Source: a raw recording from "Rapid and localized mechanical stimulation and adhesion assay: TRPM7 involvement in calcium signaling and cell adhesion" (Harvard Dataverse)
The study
The authors vibrate a soft gel beside cultured human umbilical vein endothelial cells (HUVECs) with a glass probe and measure intracellular calcium. One series varies gel coating; the other compares siRNA against the ion channel TRPM7 with non-targeting siRNA.

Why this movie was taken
It is one of many single-field recordings collected to compare conditions; this one is TRPM7 siRNA, given 2 days earlier, on fibronectin-coated 20 kPa polyacrylamide at 37 °C. Left: DIC. Right: same field, YPet/ECFP ratio of the Cameleon calcium sensor (higher = more calcium; log scale, blue <=1.5, cyan 2.0, green 2.7, yellow 3.7, red >=5). Brightness follows sensor fluorescence; colour in dim areas is unreliable. Widefield, 40x; pixel size not recorded (about 0.4 µm, inferred). 19 unevenly spaced frames over 403 s: every 30 s from 0 to 180 s, then 239, 243 and every 10 s from 253 to 313 s, then every 30 s. Imaging paused between frames 7 and 8 (180-239 s), when the probe was set about 6 µm from the cell edge, vibrated briefly (about 207 Hz) and lifted; the vibration is not filmed and the probe position not logged. Channels smoothed and background-subtracted; no bleach or drift correction.

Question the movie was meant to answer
Does the calcium ratio in the cell differ before and after the vibration, and if so where, how much and for how long?

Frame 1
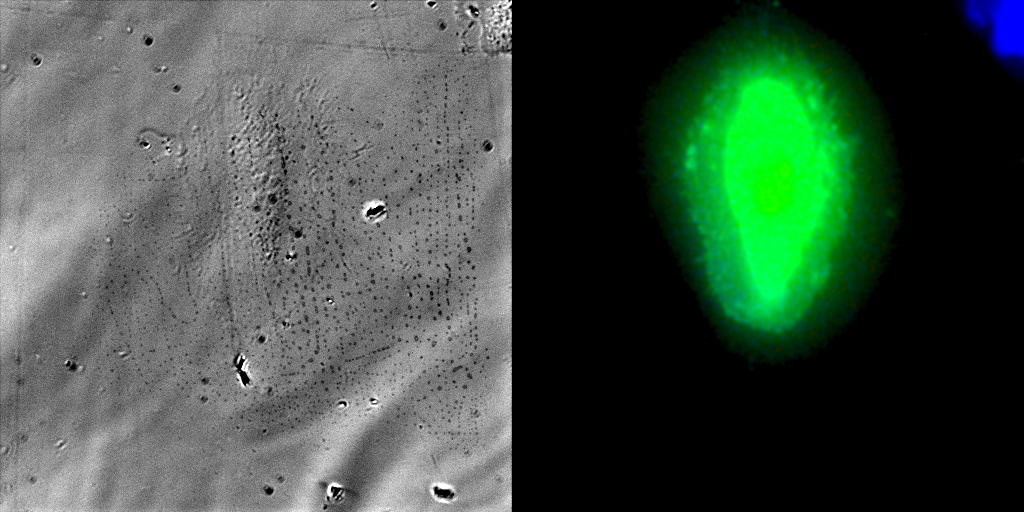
This is a single HUVEC, an endothelial cell that normally senses flow and stretch. It grips fibronectin through integrins linked to contractile actin, so displacement of the gel pulls on adhesions, cortex and membrane. Such cells generally hold cytosolic calcium near 100 nM by pumping it out and into the ER; force can raise it through mechanosensitive channels, and in HUVECs on vibrated gels this entry triggers IP3-driven ER release that carries the signal across the cell (PMC3203865). TRPM7, a calcium- and magnesium-permeable channel fused to a kinase, is one candidate entry route. Here it has been targeted by siRNA, so the test is whether a nearby gel vibration still raises calcium; the frame itself cannot show how complete the knockdown is.

Before stimulation, the cell appears at rest and attached. The Cameleon ratio is near 2.6 throughout the elongated cell body, with only a slight central rise to about 2.7 and no hot spot or wave front. The brighter body probably reflects thicker cytoplasm holding more sensor, and matches the organelle-rich granular zone in DIC. The thinner surrounding cytoplasm reads slightly lower, perhaps from background in weak signal, and the outermost rim is too dim to judge. A neighbour at the corner reads at the bottom of the scale, so absolute ratios need caution; each cell is best compared with its own baseline.

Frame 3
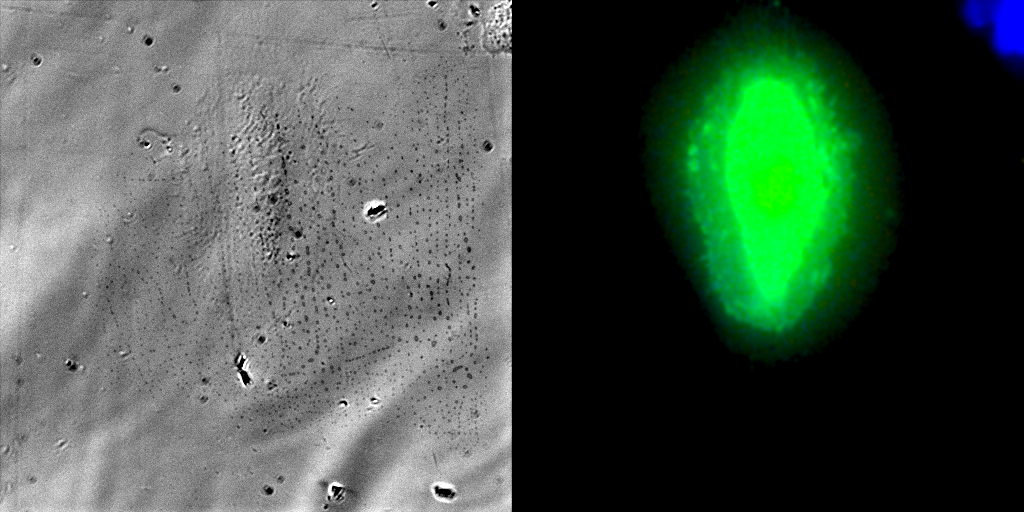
The cell holds a steady resting calcium level, with leak into the cytosol presumably balanced by plasma-membrane and ER pumps. The Cameleon ratio stays near 2.6 through the cell body, with no spontaneous spike, wave or edge-localised rise in three successive samples (about 60 s by the stated 30 s schedule, although the label reads 45 s). Endothelial cells can oscillate spontaneously, so this quiet baseline helps make a later rise interpretable, but a transient lasting only a few seconds could fall between samples.

The slightly higher central patch persists in the same place, which favours a fixed feature, perhaps the nuclear region or thicker cytoplasm, over a calcium release event. Small bright spots in the flanking cytoplasm also barely move; they are probably sensor-rich compartments or local thickenings, not calcium puffs, which last only tens of milliseconds at half-height (PMC9996433). The cell keeps its outline, so it shows no sign of retraction or detachment.

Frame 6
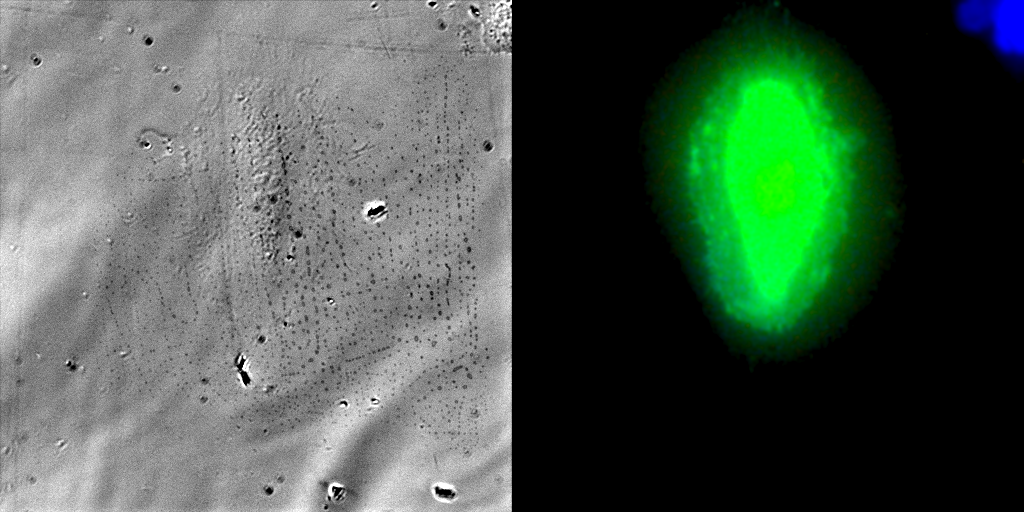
The cell is still at calcium rest, with no local change. Its Cameleon ratio stays between about 2.6 and 2.7 through the body in the next three samples (about 90 to 150 s by the stated schedule), and no rise starts at an edge or spreads. Calcium entry and removal therefore appear nearly balanced over roughly two and a half minutes. This makes slow, sustained oscillation less likely, although spikes shorter than the 30 s gap could still be missed.

The slightly higher central patch and the flanking bright spots keep their places, further favouring fixed structure over calcium release. The ratio does creep upward by about 0.04 since the start, evenly across the cell; unequal bleaching of the two fluorophores could do this, as could a slow cell-wide calcium rise, so a later change should be judged against this slope. The neighbour is active meanwhile: it has pushed its thin edge roughly 3 µm further out, probably as a lamella. The baseline does not show what TRPM7 knockdown has done, because resting calcium can be held by other leak routes and pumps.

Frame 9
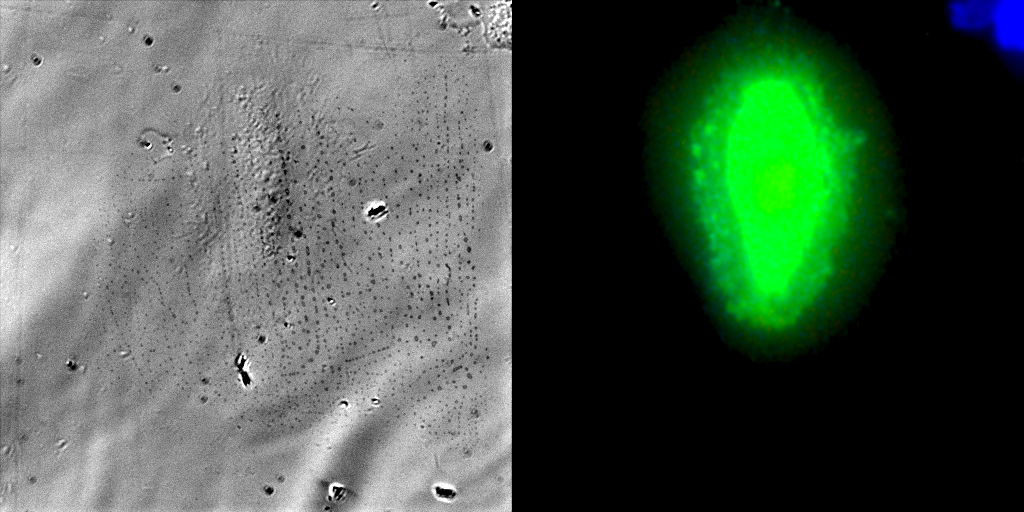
The cell has now been through the vibration: the stated schedule puts these samples at about 180, 239 and 243 s, so the unfilmed pause falls inside this interval. In the first sample after it, the cell shows a small local calcium rise at its tapered end, where the Cameleon ratio climbs from about 2.5 to 3.0, strongest at the edge and fading over about 20 µm into the cell. About 4 s later roughly half the rise is left, near 2.75. The rest of the cell follows only its earlier slow creep, so no cell-wide wave is visible, but an earlier peak could have been missed.

Probably mechanosensitive channels admitted calcium locally, and pumps, buffers and diffusion are clearing it without recruiting ER release across the cell. In HUVECs on vibrated gels, such local responses lie near the probe and were the minority in untreated cells, but the majority when ER stores or phospholipase C were blocked (PMC3203865); this end therefore probably faced the probe. Residual TRPM7 or other channels such as Piezo1 could contribute. A single misaligned sample is unlikely, because the gradient persists into the second sample and the opposite end shows no mirror-image shift. Granules in one flank also stand out differently in DIC after the pause, while the dots around the cell look the same, so local cytoplasm or organelles may have shifted. The cell remains attached.

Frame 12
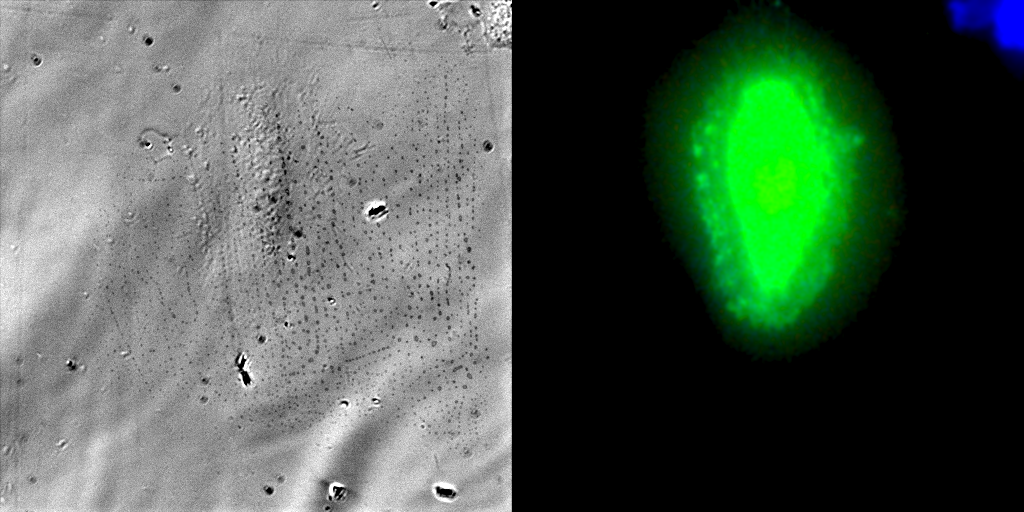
The cell is clearing the remaining calcium from its tapered end. In the next three samples (about 253, 263 and 273 s by the stated schedule), the Cameleon ratio there falls from about 2.63 to 2.56, leaving less than a tenth of the first post-vibration rise once the slow cell-wide creep is allowed for. The whole fall is close to exponential, with a time constant of about 7 s, which fits plasma-membrane and ER pumps, helped by dilution into the cell body, removing calcium as buffers release it.

The body stays near 2.7 and no second rise or travelling front appears, so the local signal did not visibly trigger regenerative IP3-driven ER release or a sustained entry phase. That would fit reduced TRPM7-dependent entry, but a weak stimulus or a body-wide peak missed before 239 s would look the same. While calcium falls, the tapered end itself thins: its sensor fluorescence is down about 10% from before the vibration and its edge has drawn back by about 1 µm. This could be slight contraction driven by the calcium rise, or passive settling of the gel or a height change. The prompt return of calcium argues against a lasting membrane tear.

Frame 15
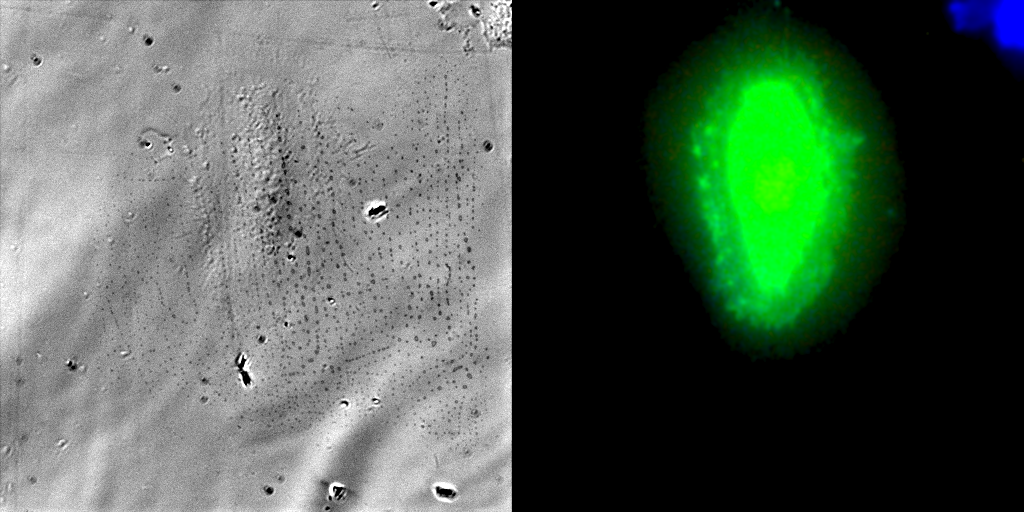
The cell is back at calcium rest. In the next three samples (about 283, 293 and 303 s by the stated schedule), its Cameleon ratio holds near 2.7 in the body and near 2.6 in the tapered end and flanks, with no second rise or spreading front.

About a minute after the first post-vibration sample, entry and removal therefore look balanced again, apart from the slow even upward creep seen since the start. In endothelial cells, substantial ER store emptying often leads to a calcium plateau through store-operated channels, or to repeated spikes. Neither appears, so the stores were probably not heavily drained, which fits a small, local entry event, though a brief spike between 10 s samples could be missed. The thinning of the tapered end has levelled off, at about 12% less sensor fluorescence than before vibration, so the cell shows a slight local withdrawal but no progressive retraction or delayed injury. This quick recovery cannot by itself be credited to TRPM7 loss: of two control-siRNA cells in the same collection, one returned almost to rest about a minute after its first post-vibration sample, whereas the other stayed high for more than three minutes.

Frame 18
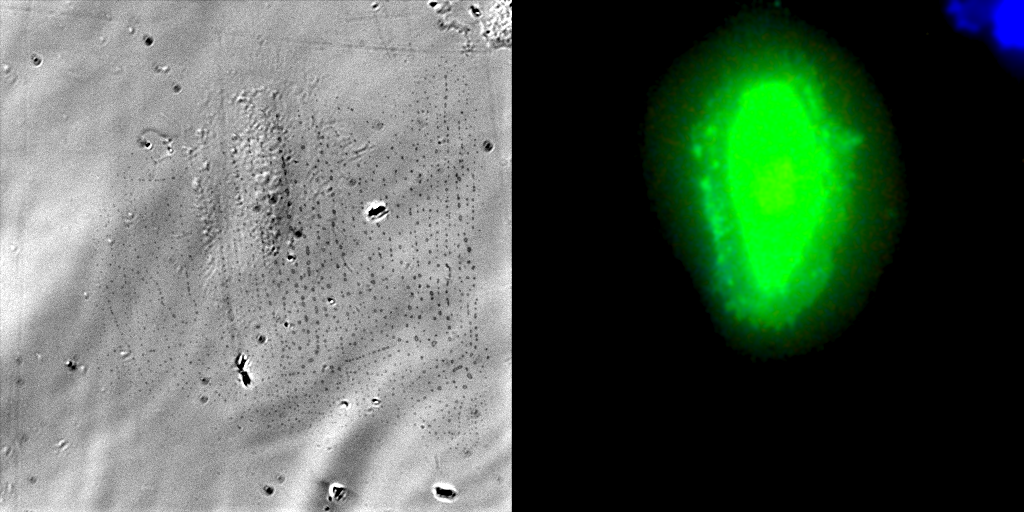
The tapered end probably admits or releases a little calcium again. In the next three samples (about 313, 343 and 373 s by the stated schedule), its Cameleon ratio is at rest near 2.55, then about 2.68 and 2.73, with the rise centred on the same small patch that responded after vibration. It is about a third of that first rise, yet two to three times the largest change in comparable patches elsewhere around the rim. The dimness of the thinned tip does not readily explain it, because the tip was equally dim at 313 s. A local re-entry through channels still sensitive to tension is one possibility, and a small ER release another; sampling every 30 s hides its time course.

The body rises only with the slow, even creep, from 2.71 to 2.73, and no front spreads inward, so there is still no sign of regenerative release or a store-operated plateau. The central patch persists, as expected of a fixed structure. The tapered end stays slightly thinner than before vibration and the cell stays spread, showing no progressive retraction.

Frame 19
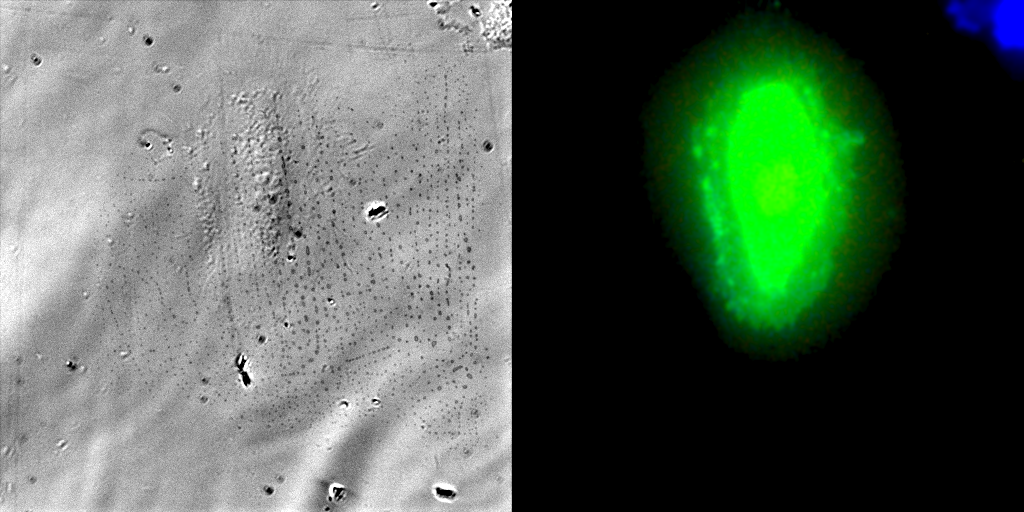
The cell ends the recording close to calcium rest. In the final sample the small second rise at the tapered end has mostly gone, with the Cameleon ratio back near 2.64 against 2.74 in the body. The body value is about 0.13 above the first sample, reached by a slow, even climb through the whole movie; unequal bleaching of the sensor could explain it, and a real slow rise cannot be excluded. The cell stays spread.

Across the movie, the clear response is the tapered-end rise from about 2.5 to 3.0, which halved in about 4 s and was nearly gone within 35 s, followed by a much weaker rise at the same place near 343 to 373 s. It probably reflects local entry through mechanosensitive channels that did not recruit visible ER-driven amplification. The lasting change is in the tapered end, which keeps about a tenth less sensor fluorescence than before vibration, as if slightly thinned or drawn back. An earlier, larger response during the pause could have been missed. The muted outcome is compatible with TRPM7 knockdown but, in one cell, cannot demonstrate its effect.

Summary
This HUVEC grips fibronectin through integrins, so gel movement can load its adhesions, cortex and membrane. In HUVECs on vibrated gels, calcium enters through stretch-activated channels and IP3-driven ER release then usually spreads it across the cell (PMC3203865); pumps restore rest.

From 0 to 180 s the cell showed no spike or wave, and its body ratio crept evenly from 2.61 to 2.66. In the first sample after the unfilmed vibration (239 s), its tapered end had risen from about 2.5 to 3.0. Half of this remained at 243 s, about a quarter at 253 s and little by 273 s. The body followed only the creep, reaching 2.74 by 403 s. A weaker rise, about a third as large, appeared at the same place at 343 and 373 s.

The cell probably admitted a little calcium locally and cleared it without visible ER amplification. It stayed attached, but its tapered end lost about 12% of its sensor fluorescence and drew back about 1 µm in the minute after vibration, and granules in one flank changed.

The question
Yes, locally. The tapered end rises by about 0.5 ratio units, the rise fades over about 20 µm inward, and it decays with a time constant near 7 s. The opposite end and body show no response beyond the slow creep, which unequal bleaching could cause. The gradient, its decay over several samples and the lack of an opposite shift elsewhere make an edge-motion artefact unlikely.

The cell's response during vibration was not filmed, so its onset and true peak are unknown. Two control-siRNA cells from the collection rose across the whole cell after vibration, from about 1.8 to 4.4 and from 2.2 to above 4. Among three other TRPM7-siRNA cells, two responded most at one edge and one rose throughout. A local response fits weaker entry or amplification, but local responses also occurred in 20% of untreated HUVECs in an earlier study (PMC3203865), so this cell cannot assign it to TRPM7 loss.

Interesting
First, the tapered end thins and draws back as its calcium falls, more than any other edge over that minute. Calcium-driven actomyosin contraction may cause it, or the gel settling or a height change. Confidence is moderate that it changes, low on the cause; a myosin inhibitor and z-stacks would help.

Second, granules in one flank form a more distinct column in DIC from the first sample after the pause, and it sharpens further to 403 s. The gel dots keep their sharpness, so a large focus change is unlikely; gel strain may have shifted organelles. Confidence is low to moderate; labelled organelles and sham probe placement would test it.

Third, the neighbour pushes its thin edge out by about 4 µm before vibration and 2 µm more across the pause, then by less than 1 µm afterwards. It is probably a protruding lamella. Vibration may have stalled it, or it may have stopped on its own; confidence is moderate in the stall and low in the cause, which unstimulated neighbours would test. Its ratio sits at the bottom of the scale throughout, so its calcium response cannot be read.

